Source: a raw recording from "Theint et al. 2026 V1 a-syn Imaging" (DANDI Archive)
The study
Lewy body dementias involve alpha-synuclein aggregates in cortical neurons and impaired visual perception. The authors inject primary visual cortex (V1) of Thy1-jRGECO1a mice with alpha-synuclein pre-formed fibrils, which seed aggregates, or a control solution, and image the awake mice through a cranial window over the following months.

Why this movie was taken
It is one of many recordings of spontaneous and visually evoked activity. Mouse 308, awake and head-fixed, faces a black screen 5 months after injection; the file does not say which injection it had. Two-photon imaging, upper layers of V1, 200 µm deep. jRGECO1a brightens in neurons and their processes when they fire; it does not report aggregates. Left: fluorescence. Right: the same field as dF/F above each pixel's 30th percentile, black 0% to white +60%; faint flickering grain is photon noise. The clip is 59.6 s (150 frames, 0.4 s apart) from a longer recording at 10 frames per second; 4 raw frames are averaged per frame, so brief events are blurred. Frames are aligned and smoothed; motion in depth and bleaching are uncorrected. Pixels are 1.1 µm. No stimulus is given.

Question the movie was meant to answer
What spontaneous activity do V1 neurons and their processes show at this time after injection?

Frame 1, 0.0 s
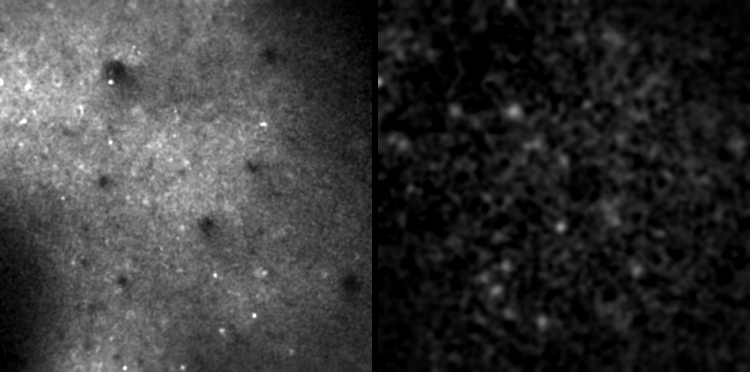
This is the upper layers of primary visual cortex in an awake mouse, where excitatory pyramidal cells, densely interwoven with dendrites and axons, are held in check by local inhibitory interneurons. Even facing a black screen, such circuits normally fire sparsely, driven by recurrent input and by signals linked to arousal and movement. When a neuron spikes, calcium enters through voltage-gated channels and binds jRGECO1a, which brightens and then fades over hundreds of milliseconds as calcium is cleared. Thy1 expression is mainly in pyramidal neurons, so interneurons can be inferred only indirectly. The recording asks how this spontaneous firing looks five months after injection; fibril seeds might disturb excitability or synapses, but this animal's treatment is unknown.

At this moment the network is mostly quiet. A few compact, roughly cell-body-sized sites are modestly above their own baseline, scattered and with no shared surge, so probably a handful of neurons are active or still recovering from earlier spikes. The diffuse fluorescence comes largely from neuropil; the round dark gaps are probably vessels cut across, and the broad dark margins probably shadows of surface vessels. The brightest specks mostly lack matching dF/F, suggesting stored indicator or lipofuscin rather than firing, and they are not evidence of aggregates.

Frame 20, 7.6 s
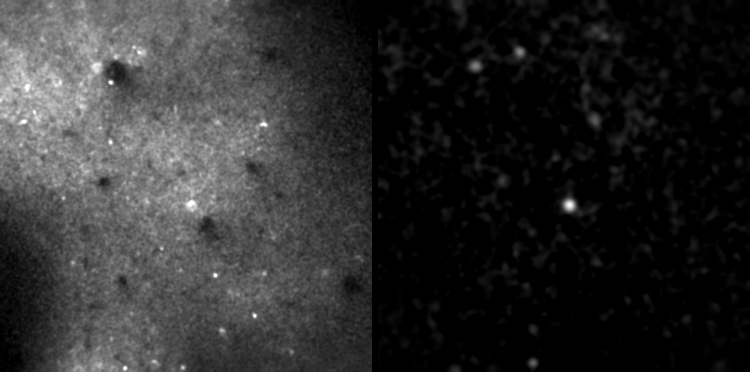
Several pyramidal neurons fire together within the first two seconds, and single cells then take turns. Diffuse dF/F rises across the field at 0.4-0.8 s, with fluorescence up about 7%, and at 1.6 s some nine cell-sized sites are bright, by the central vessel, by the large upper vessel and elsewhere. Neuropil input may therefore lead the spiking. A cell beside the central vessel, weakly raised at the start, stays strongly bright from 1.6 to 2.8 s, as does a distant cell above it, which sags around 3 s and rises again at 4.0 s. In V1 of other Thy1-jRGECO1a mice the indicator halves in only 110-180 ms [PMC6181368], so both cells probably kept spiking rather than clearing calcium slowly.

A close neighbour of the first cell flares from 4.4 s, and by 4.8 s the first cell is active again with a third nearby. The neighbour fades by 6.0 s and returns at 7.2-7.6 s, when it is the brightest cell; that needs a second burst, since leftover calcium only declines. The trio may share input or local recurrent excitation, but one coincidence cannot show that the cells are connected. Such firing is compatible with either injection.

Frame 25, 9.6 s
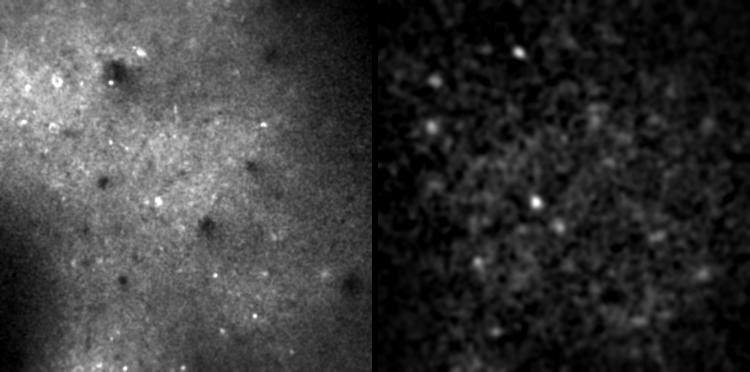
The network passes through a lull and then several pyramidal neurons fire within the same 0.4 s. The strongly active cell by the central vessel falls to a faint signal by 8.0 s, as expected if a brief burst ended and calcium was pumped out. Only weak, scattered activity follows until diffuse dF/F begins to rise at 9.2 s. At 9.6 s a different central cell brightens sharply, along with one beside the large upper vessel, two farther left, and weaker sites elsewhere. The upper-vessel cell was already active at 7.6 s and had faded, so it probably fired again.

One left-hand cell shows a bright rim around a darker centre, fitting a cell body with indicator largely outside the nucleus.

The joint rise of cells and neuropil suggests shared input, perhaps an arousal or movement signal. Motion in depth could add to the diffuse part, but explains the abrupt, cell-sized flares less well. Most cells stay silent, so this is partial recruitment rather than a network-wide discharge.

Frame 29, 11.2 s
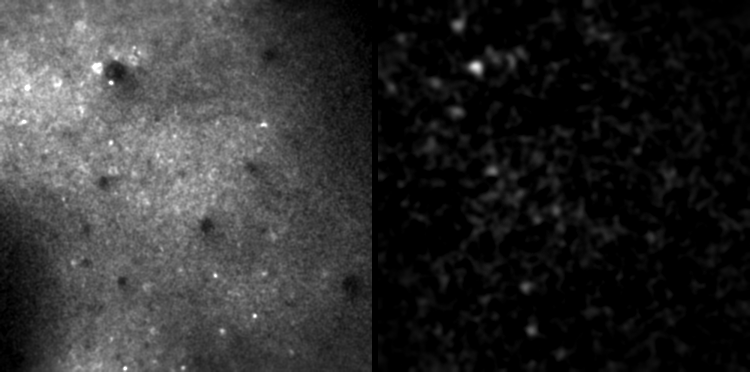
The joint event breaks up into firing by individual pyramidal neurons, and the neuropil signal subsides only afterwards. At 10.0 s the rimmed left-hand cell flares most strongly and a previously weak cell to the right brightens, just as the central cell fades; the recruited cells therefore do not all peak together. By 10.4 s these flares have mostly collapsed although diffuse dF/F is still as high as at 10.0 s. A shift of the tissue should have changed both, so these cells more probably stopped spiking and pumped out their calcium while input to the surrounding processes continued.

Other neurons then take over. A ring-like cell near the small left-hand vessel peaks at 10.8 s and dims by 11.2 s. A cell on the opposite side of the large upper vessel is raised from 10.4 s and brightest at 11.2 s, suggesting further spikes, since leftover calcium would only decline.

Diffuse dF/F is low by then, so that cell fires without a field-wide rise. Shared input has probably weakened, leaving more local or cell-specific drive.

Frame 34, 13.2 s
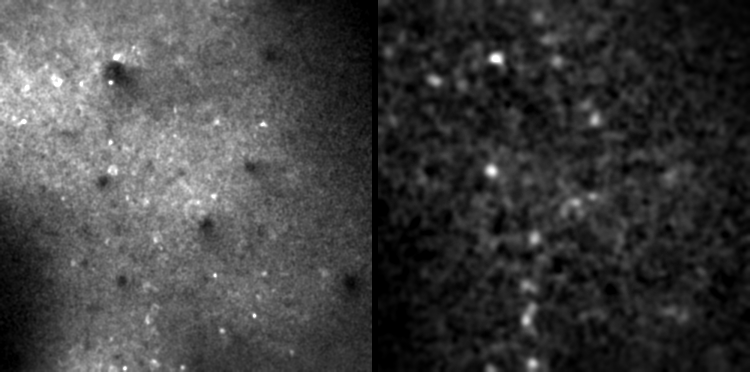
The network falls nearly quiet, then a second partly shared activation recruits scattered pyramidal neurons. The cell left of the large upper vessel dims from 11.2 s and is lost by 12.4 s, consistent with firing ending and calcium being cleared. Only a few weak, scattered cells are raised during this lull.

Diffuse dF/F returns across the field at 12.8 s, while most cells are still weak, and by 13.2 s about a dozen compact sites stand out, against about five in an average frame. The ring-like cell near the small left-hand vessel, which had faded after 10.8 s, is bright again, so it probably fired a new burst. Another cell on the upper vessel's rim also flares, with weaker sites near the central vessel and below it.

As at 9.2-9.6 s, the neuropil signal rises before the strongest cell flares, perhaps because shared input reaches many processes before some neurons spike. The thin capillary shadows and steady bright specks hold their contrast throughout, so a shift in depth is a less likely cause, though a brief one is not excluded. Such events do not establish a rhythm.

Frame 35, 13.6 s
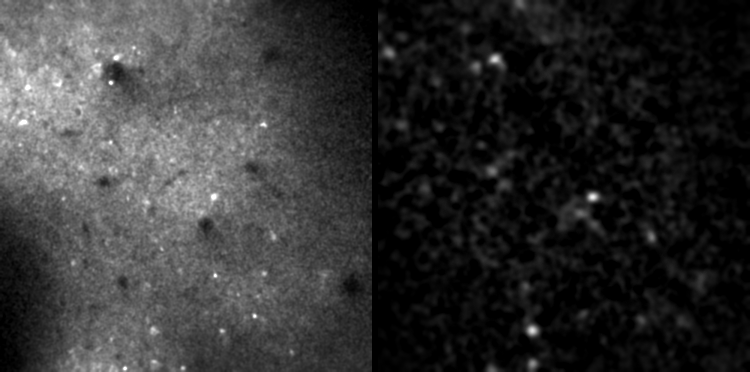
The shared activation ends within 0.4 s, about as fast as the neurons could clear their calcium. The ring-like cell by the small left-hand vessel almost vanishes, many of the cells active at 13.2 s fade, and diffuse dF/F falls to about a third. In V1 of other Thy1-jRGECO1a mice the indicator halves in 110-180 ms [PMC6181368], so one frame is enough for such a fall once spiking stops. The thin capillary shadows and the steady specks look the same before and after, so there is little sign that another layer came into view. The shared rise at 12.8-13.2 s therefore remains reasonable evidence of common input.

Some neurons outlast it. A cell just above the central vessel, weak at 13.2 s, is now among the strongest, and the cell on the upper vessel's rim dims yet stays active. In the lower field an elongated active profile gives way to a compact one that also flared at 1.6, 6.0 and 10.8 s, so this is probably a neuron firing again. Faint branching signal below the central cell may be active dendrites, but its connection to that cell is unclear.

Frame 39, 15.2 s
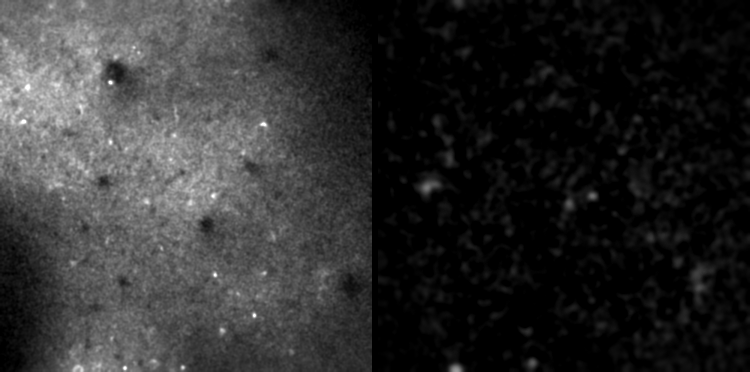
Firing now passes between single pyramidal neurons rather than building into a shared burst. The cell on the upper vessel's rim falls silent at 14.0 s as its left-hand neighbour, only weakly raised at 13.6 s, flares; the neighbour stays bright at 14.4 s, when the rim cell briefly returns, and both are fading by 14.8 s. The neighbour appears to be the cell active at 11.2 s, so this is probably a new burst. A neuron at the lower edge of the field brightens at 14.4 s, peaks at 14.8 s and is dimming by 15.2 s, its ring-like fluorescence again fitting indicator outside the nucleus. The cell above the central vessel falls to a weak signal.

Diffuse dF/F rises at 14.4-14.8 s without recruiting many cells, then collapses at 15.2 s. The sampled layer changes little over this time, so neuropil input too weak to make most neurons spike is the simpler reading, though small motion in depth cannot be ruled out. The faint, irregular patch left at 15.2 s may be active processes.

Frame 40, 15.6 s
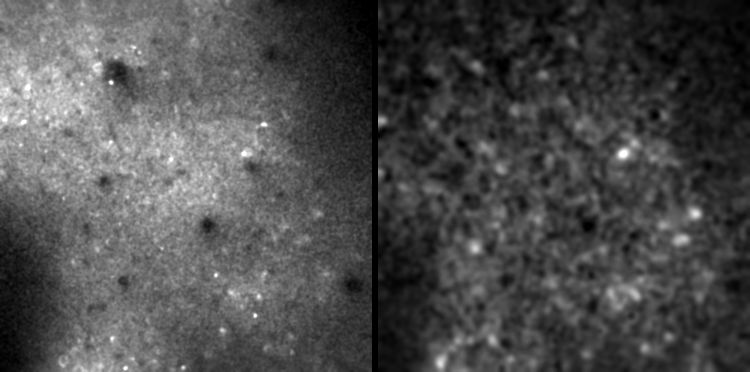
The brain shifts slightly in depth here, and at the same moment the network shows its largest field-wide rise so far. Fluorescence climbs about 12% within 0.4 s, in every part of the field. Several fine bright profiles above the central vessel vanish while others appear in the lower field, so a different layer is being sampled. The steady bright specks blur and dim rather than brighten, which rules out a stronger excitation beam. A shared burst of neuropil activity is plausible, and body movement could produce both it and the shift, but motion within the frame may add to the rise.

Against this background, about a dozen cell-sized sites stand out. The strongest is a neuron beside the small vessel right of centre, where only a tiny speck was visible before. Spiking is likely, since its rise far exceeds the diffuse one, but entry into focus could contribute. Two cells farther right are also raised. At the lower edge, the active ring-like cell gives way to a neighbouring ring, so firing may not have passed between them.

A curved signal in the lower field, much wider than one cell body, is probably active processes or several adjoining cells.

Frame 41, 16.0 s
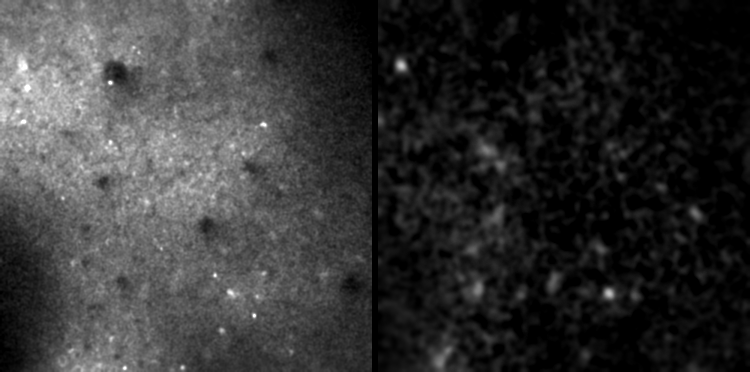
The shared activation fades within 0.4 s, and the neurons return to sparse firing. The layer reached at 15.6 s is still in view, so the shift cannot by itself explain why diffuse dF/F was high then and is low now; the field-wide rise was brief, while the change of layer lasts. Neuropil activity that stopped is the likelier cause, with blur during the movement a possible addition.

The neuron beside the small vessel right of centre drops to a faint signal, but a small bright speck stays at its position, as before the flare. With an indicator that halves in 110-180 ms in other Thy1-jRGECO1a mice [PMC6181368], this fits a short spike burst ending, though passage through focus is not excluded.

In the lower field, the broad curved signal gives way to a compact, bright profile that was not visible before 15.6 s, so it probably belongs to the newly sampled layer. At the far upper left another compact site brightens while most tissue dims; it may be a neuron firing. One right-hand cell stays raised, consistent with residual calcium or continued spiking.

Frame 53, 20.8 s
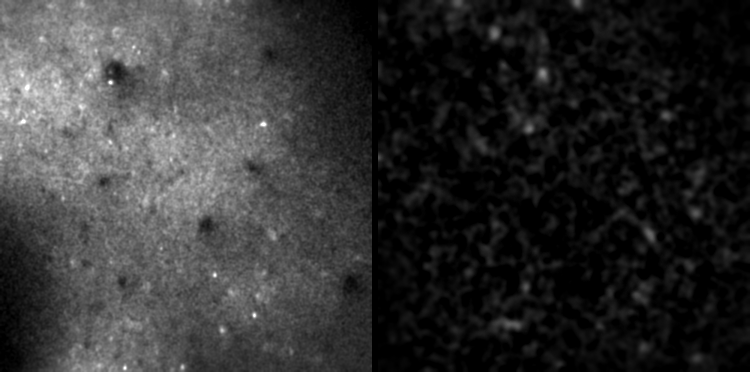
The circuit stays sparsely active for almost five seconds, with scattered neurons brightening briefly and no field-wide recruitment. The compact upper-left site is strongest at 16.4 s and gone by 16.8 s, when a small lower-field site flares; that one is lost by 17.6 s, as a short spike burst would do.

The bright lower-field profile stays raised through 17.6 s, then fades at 18.0-18.4 s, leaving faint small spots at the same place. The sampled layer is steady over these seconds and the bright specks around it hold still, so this may be a cell body of the newly sampled layer that kept firing for about two seconds and then stopped. A slight loss of focus remains possible.

A neuron beside the central vessel is weakly raised at 18.4 s and stronger at 19.2 s. The right-hand cell, raised on and off since 15.6 s, also peaks then, perhaps from renewed spiking. Diffuse dF/F rises only slightly, which could be weak shared input. By 20.0 s both cells have dimmed and other sites take over. At 20.8 s a cell right of the large upper vessel brightens, and a faint thin line meets an elongated site right of the central vessel, possibly an active dendrite.

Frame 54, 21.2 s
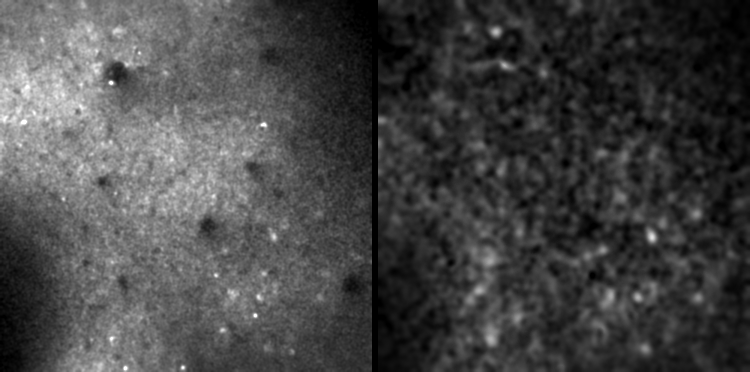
Neuropil and about a dozen compact sites brighten together across the field, most strongly in the lower half, as the brain again shifts slightly in depth. Fluorescence rises about 10%, while the steady specks blur and dim instead of brightening. Some fine profiles near the upper vessel disappear as others sharpen in the lower field, where several of the new dF/F peaks lie. Equal brightness of the layers seen before and after 15.6 s suggests that a small shift alone changes the diffuse signal little, so shared input is plausible, perhaps with body movement; individual sites that appear only now are less certain.

The elongated site right of the central vessel becomes compact and much brighter, yet the thin line that met it is lost. A soma about 10 µm wide changes little over a few micrometres of depth, but thinner processes can come and go [PMC7318612], so the cell may be firing while its dendrite, or an unrelated process, leaves focus.

A beaded line appears below and right of the central vessel, and another short line ends in a bright spot beside the large upper vessel. Their shapes fit dendrites or axons, either active or newly in focus. The cell right of that vessel dims, as after a brief burst.

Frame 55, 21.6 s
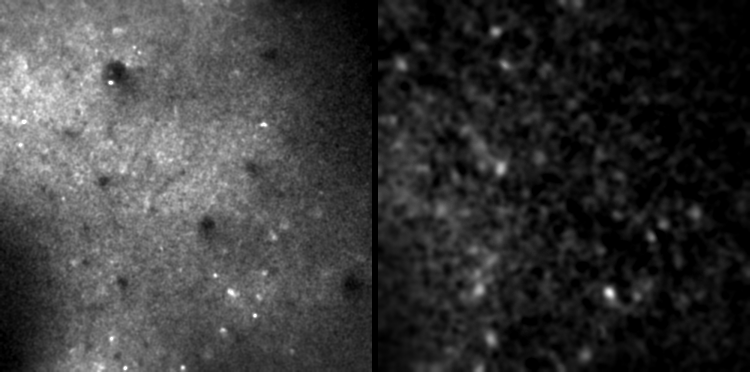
The shared activation halves within 0.4 s while the newly sampled layer stays in view, so its fading is better explained by neuropil activity subsiding than by the brain moving back. Diffuse dF/F falls most in the right half and lingers on the left, and about a dozen compact sites are still raised, so the recruited cells do not switch off together.

In the lower field, the compact, bright profile first seen at 15.6-16.0 s is now the strongest dF/F site. A neighbouring spot is brighter too, so entry into focus probably contributes, with firing also possible. A far upper-left site brightens, as one did at 16.0 s.

The beaded line below the central vessel is lost within 0.4 s. Calcium in an active process could clear that quickly, but so thin a structure could equally have slipped out of focus. The compact site right of that vessel dims but persists, compatible with residual calcium or a few further spikes.

Beside the small left-hand vessel, a cell-sized site brightens at the end of a faint oblique streak. This could be a neuron firing with an active dendrite, but the recent shift leaves that uncertain.

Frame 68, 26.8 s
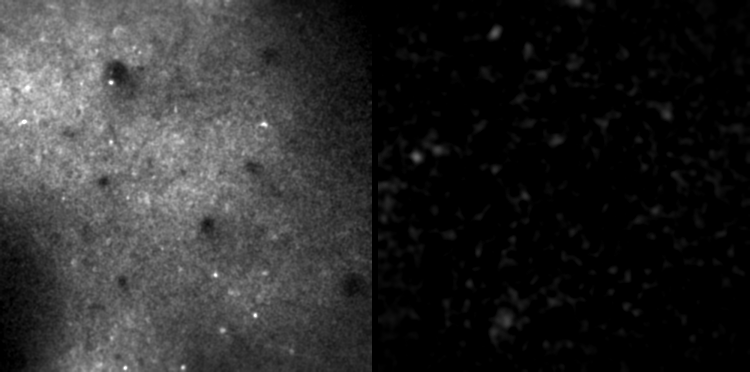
Individual pyramidal neurons fire in turn as the circuit settles into its quietest state so far. A ring-like cell in the right half flares at 22.0 s and fades within a second. A cell between the large upper vessel and the central vessel flares at 23.2 s and is lost by 24.0 s, when a cell right of the upper vessel, not the one seen there at 20.8 s, is briefly raised.

The best case for spiking is a cell left of the central vessel: weak at 23.2 s, strongest at 23.6 s, declining but still raised through 26.0 s and gone by 26.8 s. That decline is many times slower than the indicator's own decay, so the cell probably fired a strong burst followed by further spikes. Meanwhile the bright lower-field profile disappears, returns and disappears again, through focus, firing or both. The cell stays visible throughout, so focus alone explains it poorly. Faint lines near it differ between frames and cannot be assigned as its dendrites.

A far-left neuron, raised from 23.6 s and strongest at 25.6 s, fades as its neighbour brightens at 26.8 s. Diffuse dF/F is then almost absent, suggesting weak shared input, though depth motion may contribute.

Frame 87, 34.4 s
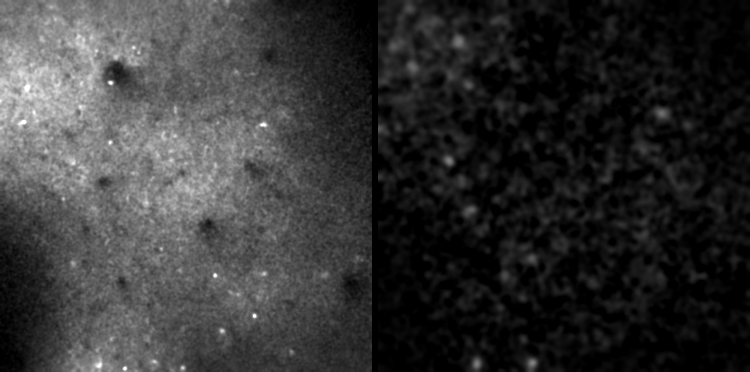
The circuit leaves its quiet state, but only for more sparse, rotating activity in single pyramidal neurons; no shared burst develops. As diffuse dF/F returns at 27.6-28.0 s, the neuron left of the central vessel that was active at 23.6 s is weakly raised again, and it is silent by 29.2 s, when different sites take over.

The strongest signal, at 32.0 s, is the compact lower-field profile. It emerges from the looser cluster seen at 29.2-30.4 s and is lost by 32.8 s. The surrounding specks hold still, which favours firing, but the sampled layer drifts over these seconds, so focus may contribute. At 32.4 s a neuron below and right of the large upper vessel flares and mostly decays within 0.4 s, and one at the far upper left brightens with it; these look like short bursts.

A site right of the large upper vessel is more modest, raised from 31.6 to 33.6 s and gone by 34.0 s. It lies close to the cell active at 24.0 s, so that cell may fire repeatedly, although the drift in depth covers the same seconds.

By 34.4 s two cell-sized sites brighten at the lower edge, along with weaker scattered ones. Diffuse dF/F is patchy, now highest at the upper left, from local neuropil input or uneven tissue movement.

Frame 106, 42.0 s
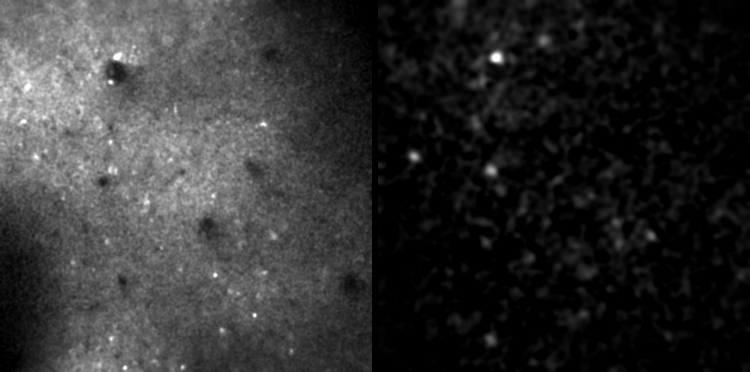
Scattered neurons and neuropil first rise together, and V1 then returns to firing by single pyramidal neurons. Diffuse dF/F builds from 34.4 s to a peak at 35.2 s, when about a dozen cells are active, including two bright adjoining ones left of the small left-hand vessel. The sampled layer shows no lasting change, so shared input is the likelier cause. The members differ in timing: the adjoining pair fades from 35.6 s, while a cell just right of the same vessel is strongest at 35.6-36.0 s. All are lost by 36.8 s. A patch wider than one cell body then appears between the large upper and central vessels, probably processes or several neighbouring cells.

From 38.4 s, as the neuropil signal falls, a cell on the large upper vessel's rim stays raised for more than three seconds and is strongest at 41.6-42.0 s. Calcium left from a single burst would decline within a fraction of a second, so sustained or repeated spiking is likely, although slow drift into focus could contribute.

The cell right of the small vessel returns at the same place at 42.0 s, fitting a second burst. A far-left neuron, strongest at 41.2 s, is then already fading. With little diffuse dF/F, this overlap is weak evidence for shared drive.

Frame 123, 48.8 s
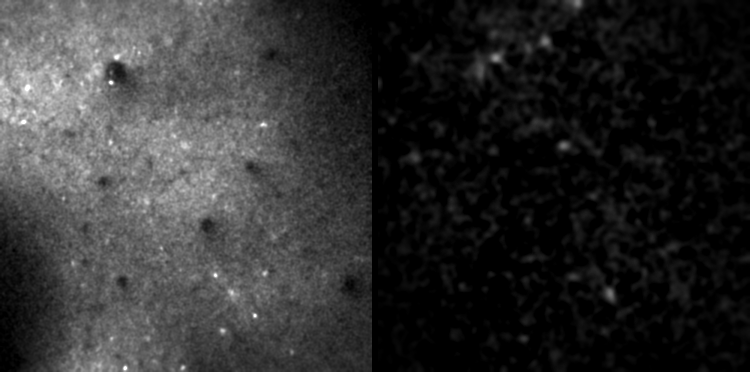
The network is briefly recruited once more and then drops back to low activity. Diffuse dF/F and about ten compact sites rise at 42.4-42.8 s and fall by 43.2 s. The sampled layer changes slightly at the same time and then stays put, so shared input fits the brief rise better than the shift does. The three cells prominent at 42.0 s are lost by 43.2 s, as bursts ending and calcium being cleared would produce, although the rim cell may also have left focus. A different neuron farther left of centre is briefly raised.

From 44.0 to 48.0 s a cell just above the large upper vessel, with a ring-like outline, stays moderately raised while weak sites elsewhere come and go. It becomes visible only after the layer changed, and it was also visible at 21.2-21.6 s, in a similar layer. Its steady plateau is therefore weak evidence of continuous spiking; a resting cell body held in focus would look much the same.

By 48.8 s it has largely gone, and the lower-field cluster has condensed into its compact profile again. Faint streaks flanking the profile may be processes. The vessel-rim cell's weak return and a newly raised cell between the upper and central vessels are only tentative evidence of spiking.

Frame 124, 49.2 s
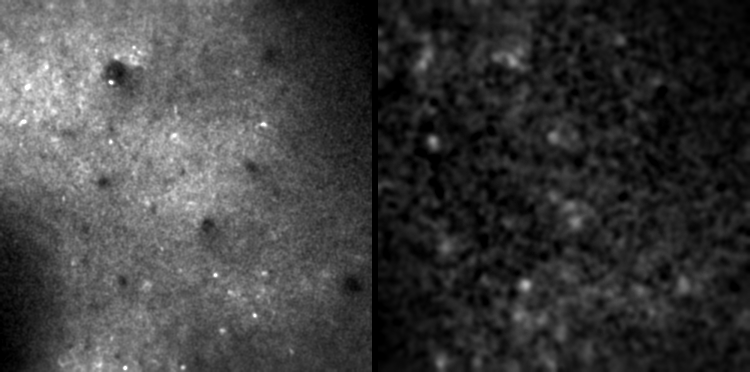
Diffuse dF/F returns across the field within 0.4 s as the brain again shifts slightly in depth, so a shared activation is plausible but individual new sites are hard to read. Fluorescence rises about 6% in every part of the field, while the steady specks do not brighten. Earlier changes of layer hardly altered the field's mean brightness, which makes the shift a poor explanation for a field-wide rise; neuropil activity linked to body movement could accompany it.

In the fluorescence, the compact lower-field profile and its flanking streaks break up into the looser cluster. The cell between the upper and central vessels is replaced by a separate profile beside it, so its rise at 48.8 s is doubtful as spiking.

A neuron just right of the small lower-left vessel gives the strongest signal. It rises from near baseline in both fluorescence and dF/F, so it may have spiked, but entry into focus could look the same. A far-left site and a pair beside the central vessel are equally uncertain.

Activity on the upper vessel's rim persists but changes shape, so it may come from neighbouring structures rather than continued firing of one cell.

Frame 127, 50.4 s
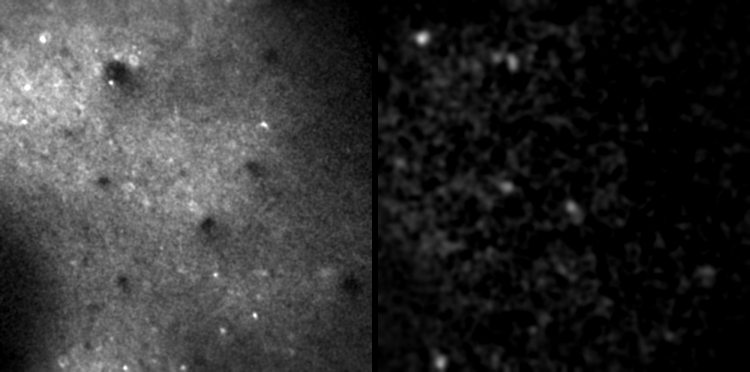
The field-wide activation builds to 49.6 s, holds at 50.0 s and ends by 50.4 s. Ten or more cell-sized sites are raised at its height, two to three times the usual number. The layer reached at 49.2 s remains broadly in view, so the rise and fall probably reflect neuropil activity more than the shift itself, although the steady specks dim at 50.4 s, showing some loss of focus as diffuse dF/F collapses, most completely in the right half.

The strong neuron near the small lower-left vessel disappears by 49.6 s. That is fast, but not too fast for an indicator that halves in 110-180 ms in other Thy1-jRGECO1a mice [PMC6181368], so a short burst is still possible. Two sites beside the small vessel right of centre appear at 49.6 s, one of them strongest at 50.0 s, and both are lost by 50.4 s. One lies where a neuron flared at 15.6 s, again during a field-wide rise and in a different layer. It may be a neuron recruited mainly when the whole network is driven, though both flares accompany movement.

The upper-left site rises gradually from 49.6 s, so some spiking is plausible. Ring-like cell bodies now stand out beside the upper vessel, right of the small left-hand vessel and near the central vessel; their raised dF/F may be sparse firing, or simply cell bodies entering focus.

